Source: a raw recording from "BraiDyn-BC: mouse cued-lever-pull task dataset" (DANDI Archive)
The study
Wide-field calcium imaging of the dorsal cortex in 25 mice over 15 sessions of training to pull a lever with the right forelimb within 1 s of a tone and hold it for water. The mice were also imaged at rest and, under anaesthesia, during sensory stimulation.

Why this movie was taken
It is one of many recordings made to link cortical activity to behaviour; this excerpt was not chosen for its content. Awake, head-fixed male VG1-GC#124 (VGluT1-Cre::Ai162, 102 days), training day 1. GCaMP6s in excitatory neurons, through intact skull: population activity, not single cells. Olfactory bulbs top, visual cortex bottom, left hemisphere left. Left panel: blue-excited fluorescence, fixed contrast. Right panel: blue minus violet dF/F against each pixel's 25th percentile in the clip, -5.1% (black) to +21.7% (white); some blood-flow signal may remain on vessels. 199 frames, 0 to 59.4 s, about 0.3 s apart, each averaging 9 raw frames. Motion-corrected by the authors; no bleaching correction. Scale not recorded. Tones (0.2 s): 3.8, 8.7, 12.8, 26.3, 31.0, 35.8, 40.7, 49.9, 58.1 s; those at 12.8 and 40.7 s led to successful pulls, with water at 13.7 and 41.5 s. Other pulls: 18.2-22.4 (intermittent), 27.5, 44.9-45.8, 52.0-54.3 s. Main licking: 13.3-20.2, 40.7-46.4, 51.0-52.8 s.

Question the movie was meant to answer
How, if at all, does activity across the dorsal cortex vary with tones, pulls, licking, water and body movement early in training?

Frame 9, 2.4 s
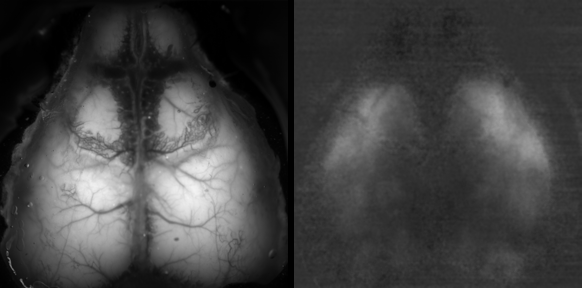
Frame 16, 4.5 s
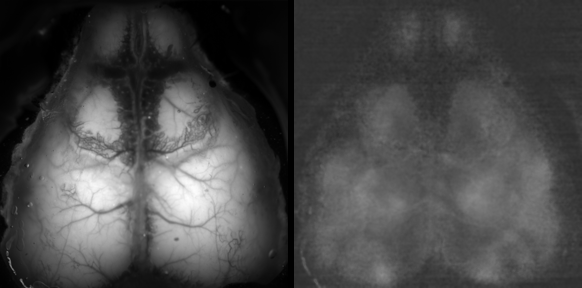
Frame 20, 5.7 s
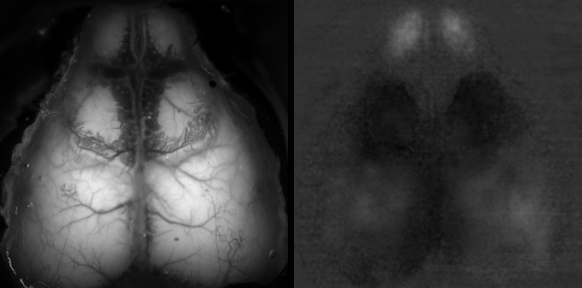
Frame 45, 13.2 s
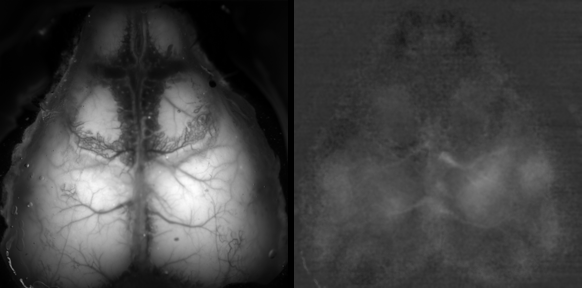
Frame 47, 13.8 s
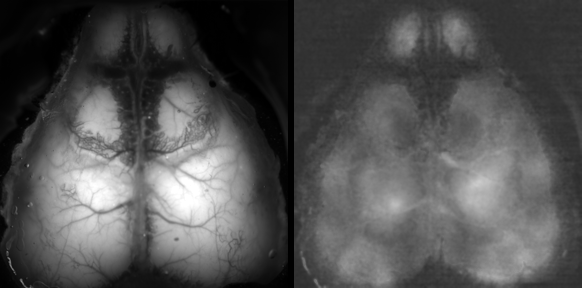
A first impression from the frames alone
Tones that fell in the frontal phase of the quiet cycle were not licked; most tones in its lateral phase were. Seen: at the unlicked tones (8.7, 35.8 s) anterolateral frontal cortex was active and limb and visual cortex lay deeply below baseline (8.4, 35.4 s). At the licked tones (3.8, 12.8, 26.3, 31.0 s) activity had already moved to lateral or parietal sensory cortex and the deep low had gone. At 40.7 s the low was lifting (40.5 s). Inference: readiness to lick may depend on the phase of a slow cycle, with a refractory frontal phase. The notes reject pattern alone as a predictor but did not test phase. Exceptions are 49.9 s (lick about 1 s late) and 58.1 s (lateral state, no lick by the end). Nine tones are too few to establish this, and low arousal could cause both the pattern and the miss.

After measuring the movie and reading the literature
Brain pattern before two ignored tones, not predictive
In one mouse, two of nine tones came while the front of the cortex was active and the rest was unusually quiet, and neither was licked, but across four recordings a frontal-dominant pattern before a tone did not predict whether the mouse would lick.

The test the claim needs, many trials with pupil, face motion and time since last lick as covariates, could not be run here. The smaller test that could be run came out against it: over four awake movies, licks within a second followed 4 of 6 tones with a frontal-dominant pre-tone pattern and 11 of 14 tones without it (Fisher p=0.61).

What was seen is real but narrow. In 2 of 9 tones (8.7 and 35.8 s) anterolateral frontal cortex was active while limb, lateral and visual cortex lay below the clip's baseline, and neither tone was licked for more than 4 s. The two maps correlate at 0.87. The low is present in raw blue fluorescence, so subtraction did not create it, although it is shallower there at 8.7 s, and the frontal rise began before the tones.

The contrast with licked tones is only partly right. At 3.8 s, licked 0.4 s later, frontal cortex was the most active of all nine tones; activity had spread to lateral cortex without leaving the front. At 40.7 s the map still resembled the unlicked pattern (0.72), and the lick is logged at the tone itself. Two tones outside the pattern, 49.9 and 58.1 s, drew no lick within a second. With all four failures counted, p=0.21.

A refractory frontal phase is not supported. On day 5 the same mouse licked promptly to 6 of 6 tones, including a frontal-high one (57.9 s) and one in a limb and visual low (44.8 s). No short regular cycle was found.

The best reading, an inference, is coincidence: this quiet-interval pattern fills 44% of quiet frames and the mouse was a beginner. Time since the last lick separated failures better than the map (AUC 0.89 against 0.47 pooled), though 31.0 and 35.8 s, both 3.7 s after a lick, had opposite outcomes. Low arousal, which I first favoured, is not shown: movement and olfactory-bulb signals separate the outcomes poorly. Evidence against coincidence is that the narrow conjunction of frontal activity with a lateral low was unlicked 2 of 2 times (p=0.05, post hoc), and no usable tone elsewhere met it, so that version is untested.

The source passages read do not report this. The nearest paper, opened as an abstract only, already states that the phase of a resting cortical mode at a random cue predicts lever pulling in mice; earlier widefield work ties pre-stimulus state to engagement and misses and pulls to slow phases. What would be new is only this particular map and the lick outcome.

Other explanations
1. Pause after the last lick (about 20%). FOR: shorter time since the last lick separates tones not licked within 1 s better than the map does (AUC 0.91, 4 v 4 in this clip; 0.89, 5 v 12 pooled); both index tones came 3.7-4.1 s after licking. AGAINST: 31.0 s came 3.7 s after licking, as did 35.8 s, and was licked; mouse #129 licked at 3.4-4.0 s; task timing couples a lick to a later next tone.
2. A cortex-wide low or low arousal lowers responding (about 20%). FOR: lateral signal separates the two index tones perfectly; published work links pre-cue state to engagement. AGAINST: n=2; limb below -2 was licked in 3 of 5 tones, Fisher p=0.56, one of these 3 with lick contact at the tone itself; lateral p=0.10-0.14 when all four are counted; movement and bulb do not show lower arousal specific to those tones.
3. A refractory frontal phase of an intrinsic slow cycle (about 5%). FOR: the two events; a preprint abstract that phase predicts pulling. AGAINST: frontal-high tones at 3.8 s (day 1) and 57.9 s (day 5) licked at 0.4 and 0.3 s; 'F-L>2 and frontal>1' licked in 2 of 4; no short regular cycle.
4. Processing artefact. Subtraction excluded by the raw channel; baseline choice and clipping affect depth only. Averaging to 0.3 s frames limits timing, so the order of tone and frontal peak at 8.7 s is known only to a frame.
5. Tone-evoked frontal activity. Excluded as the origin (rising in frames 28-29 and 116-119); a further rise after the tone (+3.1, +2.8) could be partly evoked.

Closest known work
PMC13738511 (bioRxiv; same work as PMC13746218, arXiv), both opened, abstract only. SAME: mouse cortex-wide calcium imaging; the phase of a rotational mode found at rest, when a randomly timed cue arrives, predicts whether the animal pulls a lever: the general form of this idea. DIFFERS: outcome is the pull; no frontal refractory phase named; the abstract does not name the dataset. Left as new: only the particular map and the lick outcome, on two tones.
PMC7758730 (opened, passages). SAME: pre-stimulus widefield state differs between choice and miss trials, is global and tracks engagement and reaction time. DIFFERS: 3-6 Hz power in trained mice; baseline fluorescence was lower before choice, the opposite sign to a low preceding misses.
PMC9671502 (opened, passages). SAME: lever pulls fall in narrow phases of slow widefield oscillations. DIFFERS: self-initiated; pulls follow inhibition over about 5 s.
PMC6510533 (not opened, search abstract only): ongoing bilateral fluctuations explain sensory response variability.

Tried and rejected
Frontal alone: weak, and 3.8 s is the highest. Bulb as arousal proxy and movement as predictor: do not separate outcomes well. Five-frame window: 3.8 s (F-L 5.0, licked) exceeds both index tones; 1-3 frames do not. Whole-map template: 40.7 s scores 0.72 and day-5 44.8 s 0.57, but day-5 57.9 s only -0.05 although its frontal ROI is high, so it opposes the F-L score and not the exact map. Over-correction: rejected. Regular cycle: not found. My earlier emphasis on low arousal was withdrawn after a check. Not run: full-session trials, pupil, face motion, held-out mice.

